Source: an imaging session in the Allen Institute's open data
# One picture that acts much like a blank screen: the balance among inhibitory cells in mouse visual cortex

A mouse runs on a wheel and watches eight familiar photographs, one at a time. Each sets its own balance among the inhibitory neurons in a small patch of its primary visual cortex, but one stands out. When it appears, about one cell in eight drops away at once. Over the next five seconds, about half of the population grows more active. A picture that evokes one of the weakest flash responses ends up producing the most activity in the inhibitory network.

Many of the same cells move in the same directions when the screen goes blank. This session suggests a balance with two sides: a large population, commonest near the surface, that prefers a blank screen to the flashed pictures, and a smaller, deeper one that needs a pattern. Running lifts both sides together. Neither side explains why the mouse sometimes fails at its task.

## The cells and the experiment

Cortical inhibitory neurons inhibit one another as well as the excitatory cells around them. Parvalbumin (PV) cells restrain excitatory cell bodies, somatostatin (SST) cells restrain dendrites, and VIP cells mainly restrain SST cells, which inhibit them in return. Layer 1 holds further types. Most experiments watch one type at a time. In this four-month-old female, all inhibitory types could express the calcium indicator jGCaMP8s, so they were seen together, but without labels. Every assignment to a type below is an inference.

Eight planes, from 36 to 304 µm deep, were imaged about 9.5 times a second for 75 minutes. The tissue drifted, so the account rests on the 426 of 593 cell bodies that stayed clear of the edges and changed less than twofold in brightness. At most a handful appeared in two planes. Activity is given as ΔF/F, the percentage by which fluorescence exceeds its baseline, and differences are given in percentage points.

The mouse was at a late stage of training in change detection. An image flashed for 0.25 s, followed by 0.5 s of grey, and repeated until another image replaced it. Licking promptly after the change earned water. No flashes were omitted. Five minutes of grey screen came before and after the hour of task, and a 30-second film, shown ten times, ended the session.

This mouse was a tireless runner. For the first 34 minutes of the task it averaged 41 cm/s, braked to lick, and answered 86% of changes, although premature licks cut short 60% of trials. Then its performance fell abruptly to 23%, some of it perhaps accidental contact with the spout, and it began to alternate sprints with short pauses.

## 1. Two groups take turns, and depth predicts which cells prefer a blank screen

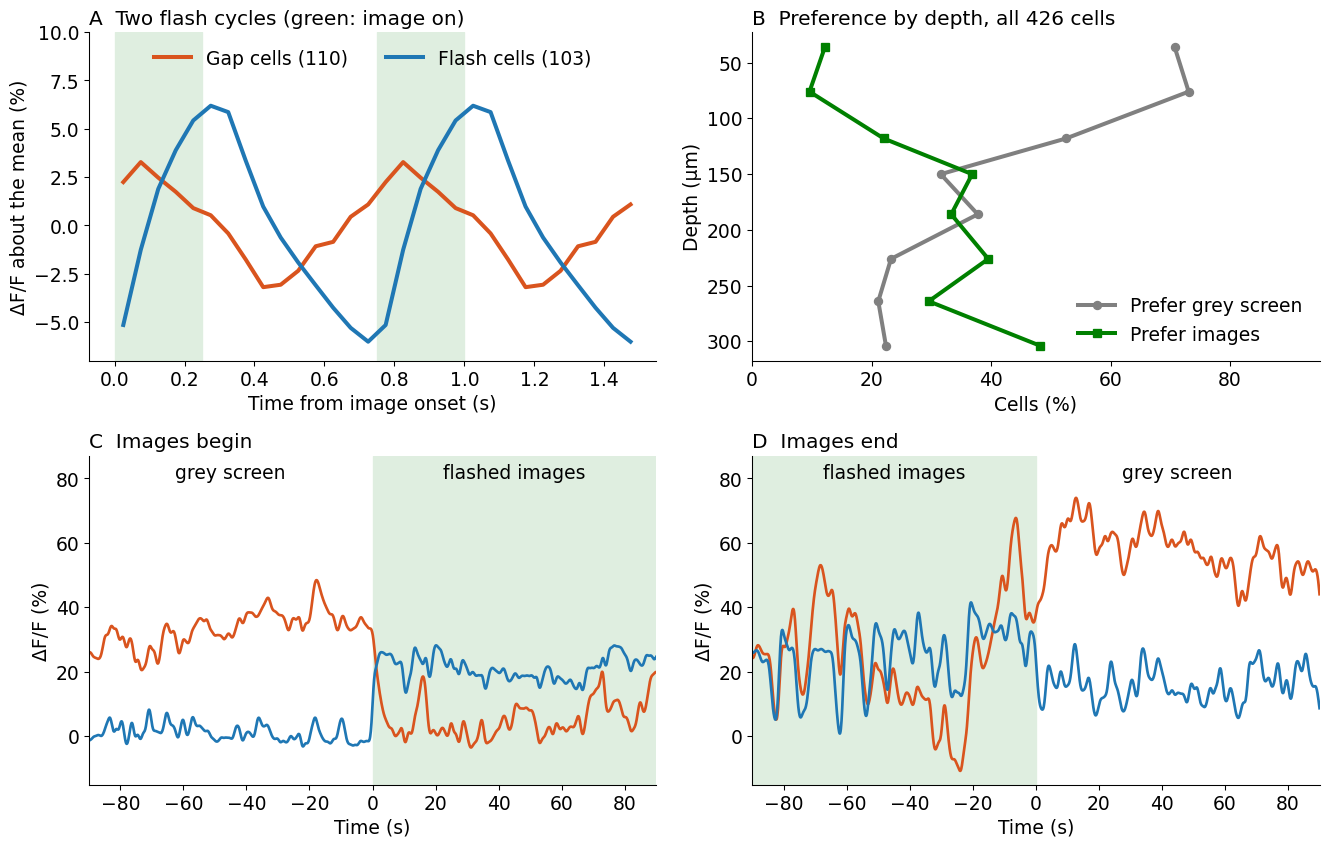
About a quarter of the cells, 103, rose with each flash and decayed through the gap that followed. These "flash cells" began rising within 0.1 s and peaked at about 0.3 s, with a swing of 12 points. Another 110, the "gap cells", reached their low point about 0.4 s after image onset, climbed through the grey interval, and turned downward shortly after the next image arrived. Their swing was about 6 points. The groups are the two ends of a continuum, so their sizes depend on where the lines are drawn. A cell's place on it held from the early to the late part of the task (correlation 0.85), and nearly all members kept their label when the surrounding glow from axons and dendrites, the neuropil, was subtracted in full.

A climb before each flash looks like anticipation, but gap cells did not need a flash to look forward to. As a group they were more active on a continuous grey screen than during the task. When the images began, gap cells fell from 33% to 12% ΔF/F, while flash cells rose from 1% to 22%. When the images ended an hour later, gap cells rose from 30% to 57% and flash cells fell from 29% to 17%. Each transition happened only once, but these levels come from running at similar speeds, and steady drift cannot produce both a change and its reversal.

In the three planes from 36 to 118 µm, 64% of all cells preferred grey at both transitions. At 264 and 304 µm only 22% did. Gap cells themselves were less neatly layered: they made up 44% of cells at 76 µm and 9% at 186 µm, but 31% again at 264 µm. Nearly nine in ten shallow gap cells preferred grey, against about a third of the deep ones.

In other mice doing this task, identified VIP cells ramp up between familiar images and are suppressed by them (Garrett et al., 2020, eLife). Many gap cells are therefore probably VIP cells, joined near the surface by layer 1 types. The simplest mechanism for their ramp is recovery from inhibition, interrupted every 0.75 s by another flash.

## 2. One photograph tips the network toward its blank-screen state

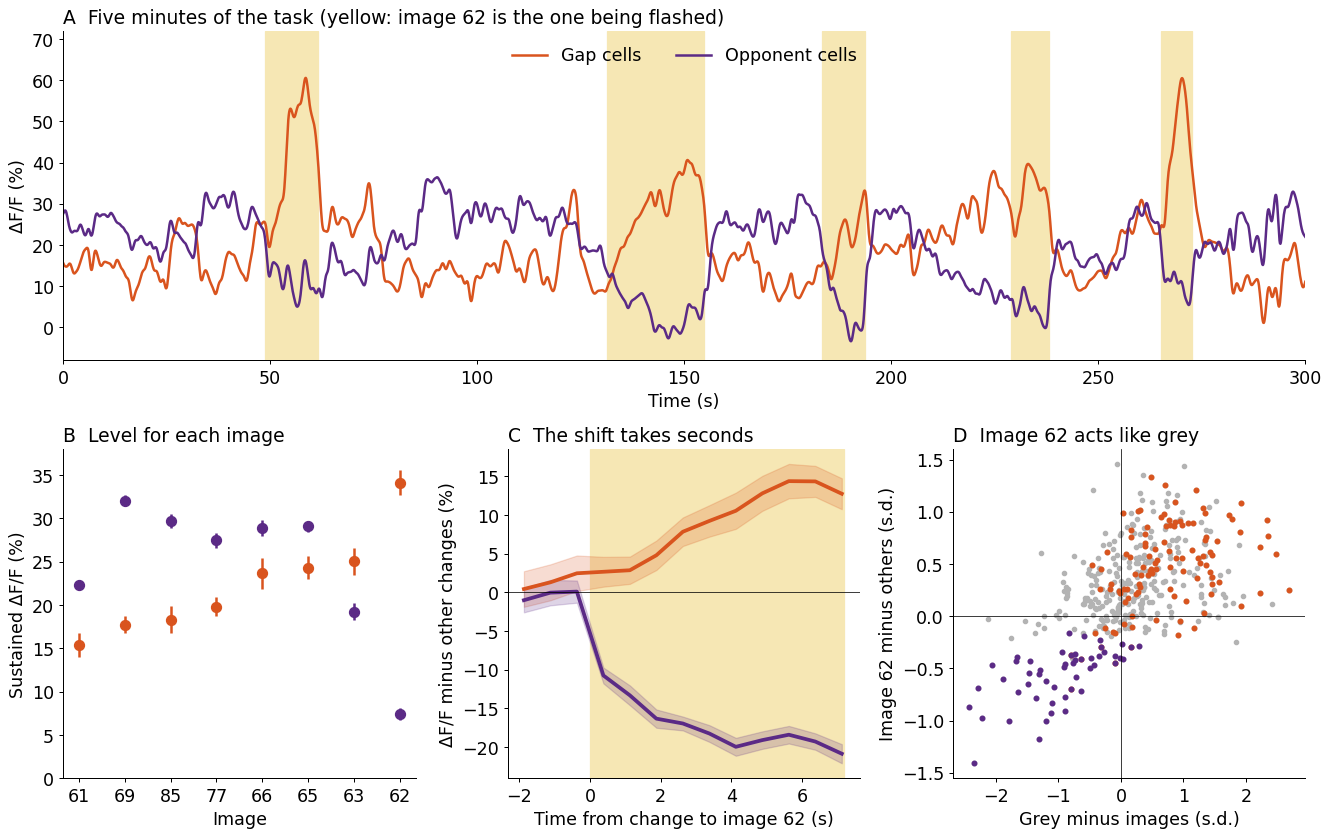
While the picture catalogued as image 62 was repeating, 225 cells (53%), spread over all depths, held a reliably higher level than during the other images, and 51 (12%) held a lower one. Gap cells averaged 34% ΔF/F, against 21% for the other pictures. The 51 cells that moved the other way, here called "opponent cells", averaged 7% against 27%. The population as a whole was at its most active, 23% against 16%. Yet flash cells gave image 62 their smallest response, 6 points per flash compared with 10 to 11 for each of the other seven, a shortfall due mostly to the opponent cells among them.

The other pictures were far from interchangeable. Across them, gap cells ranged from 15% to 25% and opponent cells from 19% to 32%. Image 63 leaned the same way as image 62, while images 61 and 69 each lowered about half of the cells or more.

The opponent cells were a distinctive set. Most, 32, were flash cells, and only six were gap cells. They made up 38% of the deepest plane, 8% of the other planes together, and none of the shallowest. They sat at baseline on the grey screen, between −1% and 3%, and at about 35% in the adjoining minutes of the task. Across all cells, the effect of image 62 resembled the effect of a blank screen, with a correlation of 0.54, or 0.3 without the opponent cells. The other images ranged from −0.3 to about 0.15.

The two sides moved at different speeds. Relative to changes to other pictures, opponent cells completed about half of their fall within the first flash cycle. Gap cells barely changed for two cycles, were halfway up after about 3 s, and peaked at 5 to 6 s. Their activity thus depended on the last several flashes.

The effect was measured over 27 separate appearances of the image. Of 39 cells picked as opponents from the early part of the task alone, all 39 moved the same way in the late part. The mouse ran at 51 cm/s during image 62 and at 48 to 53 cm/s during the others. Nor did neuropil subtraction create the fall, since 49 of the 51 cells also dimmed in their uncorrected fluorescence.

Identified VIP cells prefer low contrast and SST cells high contrast, and their mutual inhibition has been proposed to adjust cortical gain for weak inputs (Millman et al., 2020, eLife). A plausible reading is that image 62 offers little contrast in the part of the scene this patch sees. SST-like opponent cells then lose their drive, and the cells they inhibit are released. That is a guess, because the pictures and receptive fields were not available. The slow rise could reflect lingering inhibition, gradual build-up of firing, or slow calcium clearance.

Evidence that the two sides inhibit each other directly was weak. Across the other seven images their levels were not reliably opposed. Their unexplained fluctuations were slightly anticorrelated (−0.18), but this became positive (+0.54) without neuropil subtraction. The opposition produced by the stimulus is secure, while the connection behind it is not.

## 3. Running lifts both sides, and the lift begins as the mouse stirs

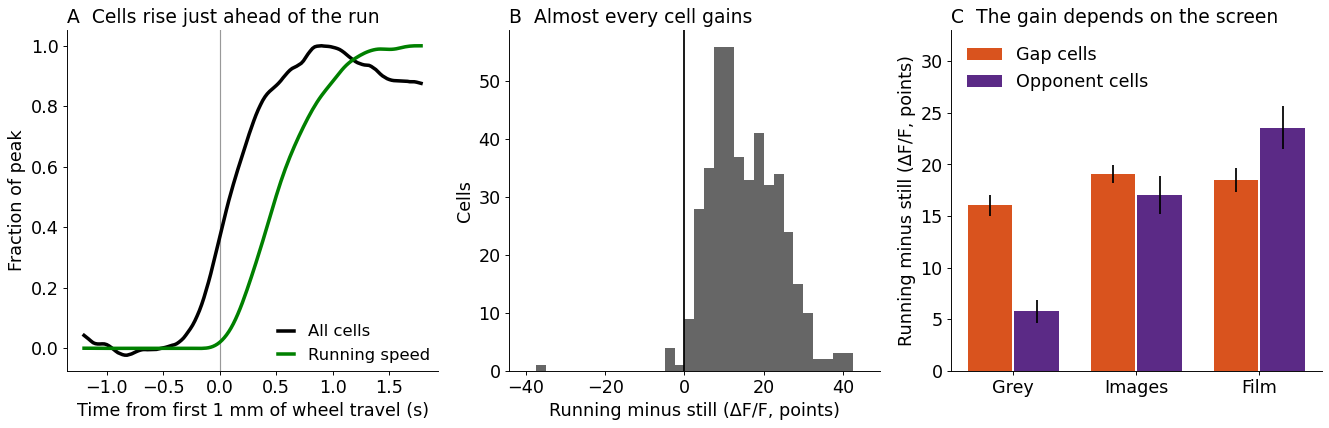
The pauses late in the task allowed running to be compared with standing still. Running reliably raised 390 cells (92%) and lowered three. With full neuropil subtraction, the counts were 342 and 14. The population mean went from 4.5% to 20% ΔF/F. This behaved more like a switch than a speedometer: activity was 18.6% at 10 to 30 cm/s and 19.5% above 60 cm/s.

Across 76 starts from rest, the population began to rise about 0.2 s before the wheel had travelled its first millimetre (95% interval 0.16 to 0.30 s), and was over a third of the way to its peak by then. Most runs were preceded by still smaller twitches of the wheel, and the cells led these by less than 0.1 s. A rise of the same sign in so many cells, ahead of the first strides, is hard to attribute to footfalls shaking cells out of focus. It suggests a signal that accompanies the start of movement, perhaps from cholinergic or motor pathways. Preparation, arousal and postural shifts could not be separated.

Running also strengthened visual responses. Flash cells responded with 9.9 points per flash during running and 4.4 during pauses, and 98% of them changed in that direction. A classifier reading single flashes that it had not been trained on named the image 81% of the time during running and 57% during pauses, where chance is 12.5%.

The two sides differed in what they needed from the screen. Running added 16 points to gap cells on grey, 19 during images and 18 during the film. It added only 6 points to opponent cells on grey, but 17 during images and 24 during the film. The grey estimate rests on just 40 s or so of stillness.

Running may therefore act on gap cells fairly directly, and on opponent cells by amplifying the visual excitation they receive. Identified cells offer only a partial parallel. VIP and PV cells respond to running even in darkness, whereas SST cells largely do not (Pakan et al., 2016, eLife). In that study, however, a plain grey screen was enough for SST cells to respond to running, so the opponent cells' need for a pattern does not mark them as SST cells.

## 4. The cells register changes that the mouse misses

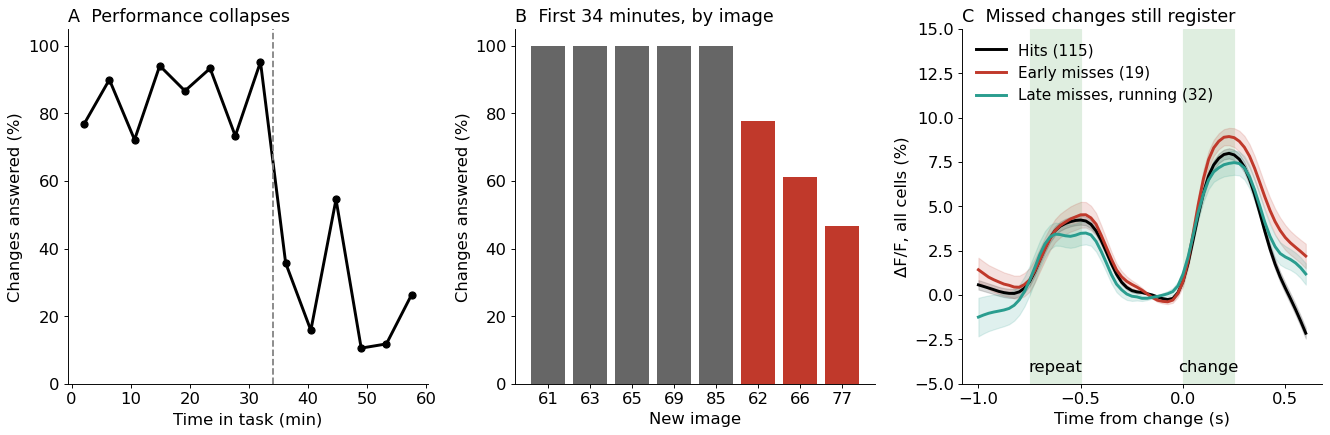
Even while performing well, the mouse had blind spots. It answered all 83 changes to five of the pictures. Its 19 misses all fell on the other three: it caught 14 of 18 changes to image 62, 11 of 18 to image 66, and 7 of 15 to image 77. None of 5,000 shuffles produced so uneven a pattern. The preference showed in its legs as well. Each repeat of one of the five easy pictures slowed it by 6 to 9 cm/s, whereas the three hard ones slowed it by only 2 to 3 cm/s.

The inhibitory cells did not share these blind spots. A change evoked nearly twice the response of a repeat, with 207 cells reliably enhanced and two reduced. The population response was 7.4 points on hits and 8.5 on early misses. After performance collapsed, changes missed while running still evoked 7.0 points, and those missed during pauses about 4. The classifier named the new image on 102 of 115 hits, 18 of 19 early misses, and 31 of 32 late misses during running. Among changes to the three hard pictures, only six cells distinguished hits from misses, about the number expected by chance.

This also limits the importance of the second finding for behaviour. Image 62 was among the hard pictures, but the hardest, image 77, drove flash cells as strongly as any.

The larger response to a change probably reflects fresh excitatory inputs that have not adapted to the preceding repeats. The failures to act most likely arise elsewhere, either in cortex that sees other parts of the picture or in circuits that turn vision into action. Satiety is a reasonable guess for the late collapse.

## 5. Licks get almost no advance signal, and stopping to drink brings a dip

The cells said little about an impending lick. Among 828 repeated flashes that came after a few seconds without licking, the mouse stopped and licked prematurely on 83. Population activity in the preceding 0.75 s predicted those errors with a score of 0.58, on a scale where 0.5 is chance and 1 is perfect; shuffled data reached 0.57. Recent running speed and elapsed time scored 0.72, and adding the cells left that at 0.72.

On hits, the mouse began braking about 0.15 s after the change and licked at a median of 0.46 s. In the second after the water arrived, 369 cells fell below their level before the change, and seven rose. No gap cell rose. The dip need not reflect reward, because briefer, unrewarded stops also lowered most cells, by 3 points on average against 8. Elsewhere, reward activates most VIP cells across the cortex during initial learning of an auditory task (Szadai et al., 2022, eLife). Here, losing the running signal could have hidden a smaller reward response.

The mouse then sprinted away at about 65 cm/s, yet two to four seconds after the change its gap cells were still 6 points low and its opponent cells 5 points high. Unrewarded stops left no such trace. Missed changes left a similar but less certain one, of about 4 points in each direction once each picture's usual level was allowed for. At least part of the cause is therefore probably the new picture, which may tip the balance toward the image side until its inputs adapt.

## 6. Activity is dense, and its large events are slow

These cells were not sparse responders. Each picture reliably raised 30% to 59% of them, or 16% to 34% with full neuropil subtraction. The typical flash cell responded to six of the eight pictures with at least half its best response. Broad tuning still carried information, as the sustained level of 416 of the 426 cells depended on which picture was repeating.

Most traces wandered around a raised level. Only 22 cells (5%) had the strongly lopsided activity expected from rare bursts on a silent background, meaning a skewness above 2; the median was 0.47. Large events, standing five times above the noise in lightly smoothed traces, occurred 0.6 times a minute in the median cell, 1.4 times in gap cells and 0.7 times in flash cells. In the 299 cells with enough events to measure, they typically reached 66 points, a size set mostly by that threshold, and lasted 4 s at half height, spanning five flashes. With smaller events included, the typical duration was nearer 2 s.

Such events are probably episodes of sustained firing, and single spikes were not resolved. The breadth of tuning fits the established view that inhibitory cells pool input from many differently tuned excitatory neighbours.

## 7. The film drives opponent cells without silencing gap cells

If the two sides formed a strict seesaw, a rich stimulus should silence the cells that prefer grey. The film did not. During running, the population went from 32% ΔF/F on the preceding grey screen to 63% on the first showing and 50% on later ones. The last minutes of the task had produced only 23%. Of the 51 opponent cells, 44 were more active during the film than on grey. Gap cells rose only on the first showing, from 47% to 67%, and then settled at 44%, slightly below their level on grey.

The first showing was special throughout the population. Over the opening 12 s, gap cells averaged 79% on the first pass and 52% on the second, and 93% of them declined, although the mouse ran faster the second time. The remaining cells fell from 76% to 58%, and 85% of them declined.

Novel images are known to drive the VIP cells that familiar images suppress (Garrett et al., 2020). The film's abrupt arrival may have recruited a similar input. So widespread a surge could equally reflect arousal or visual inputs that had not yet adapted, and the mouse may have seen the film on earlier days.

## What this adds up to

In this one patch of one mouse, the picture on the screen set the balance among inhibitory cells, and running lifted nearly all of them. The balance could swing a long way between two photographs from the same training set, and took seconds to settle. Because many of the cells that rose probably inhibit other inhibitory cells, more activity in this population need not mean more inhibition of excitatory neurons, which were not recorded. The clearest prediction is molecular: if the contrast explanation is right, many of the cells that fall during image 62 and rest on grey should turn out to express somatostatin.

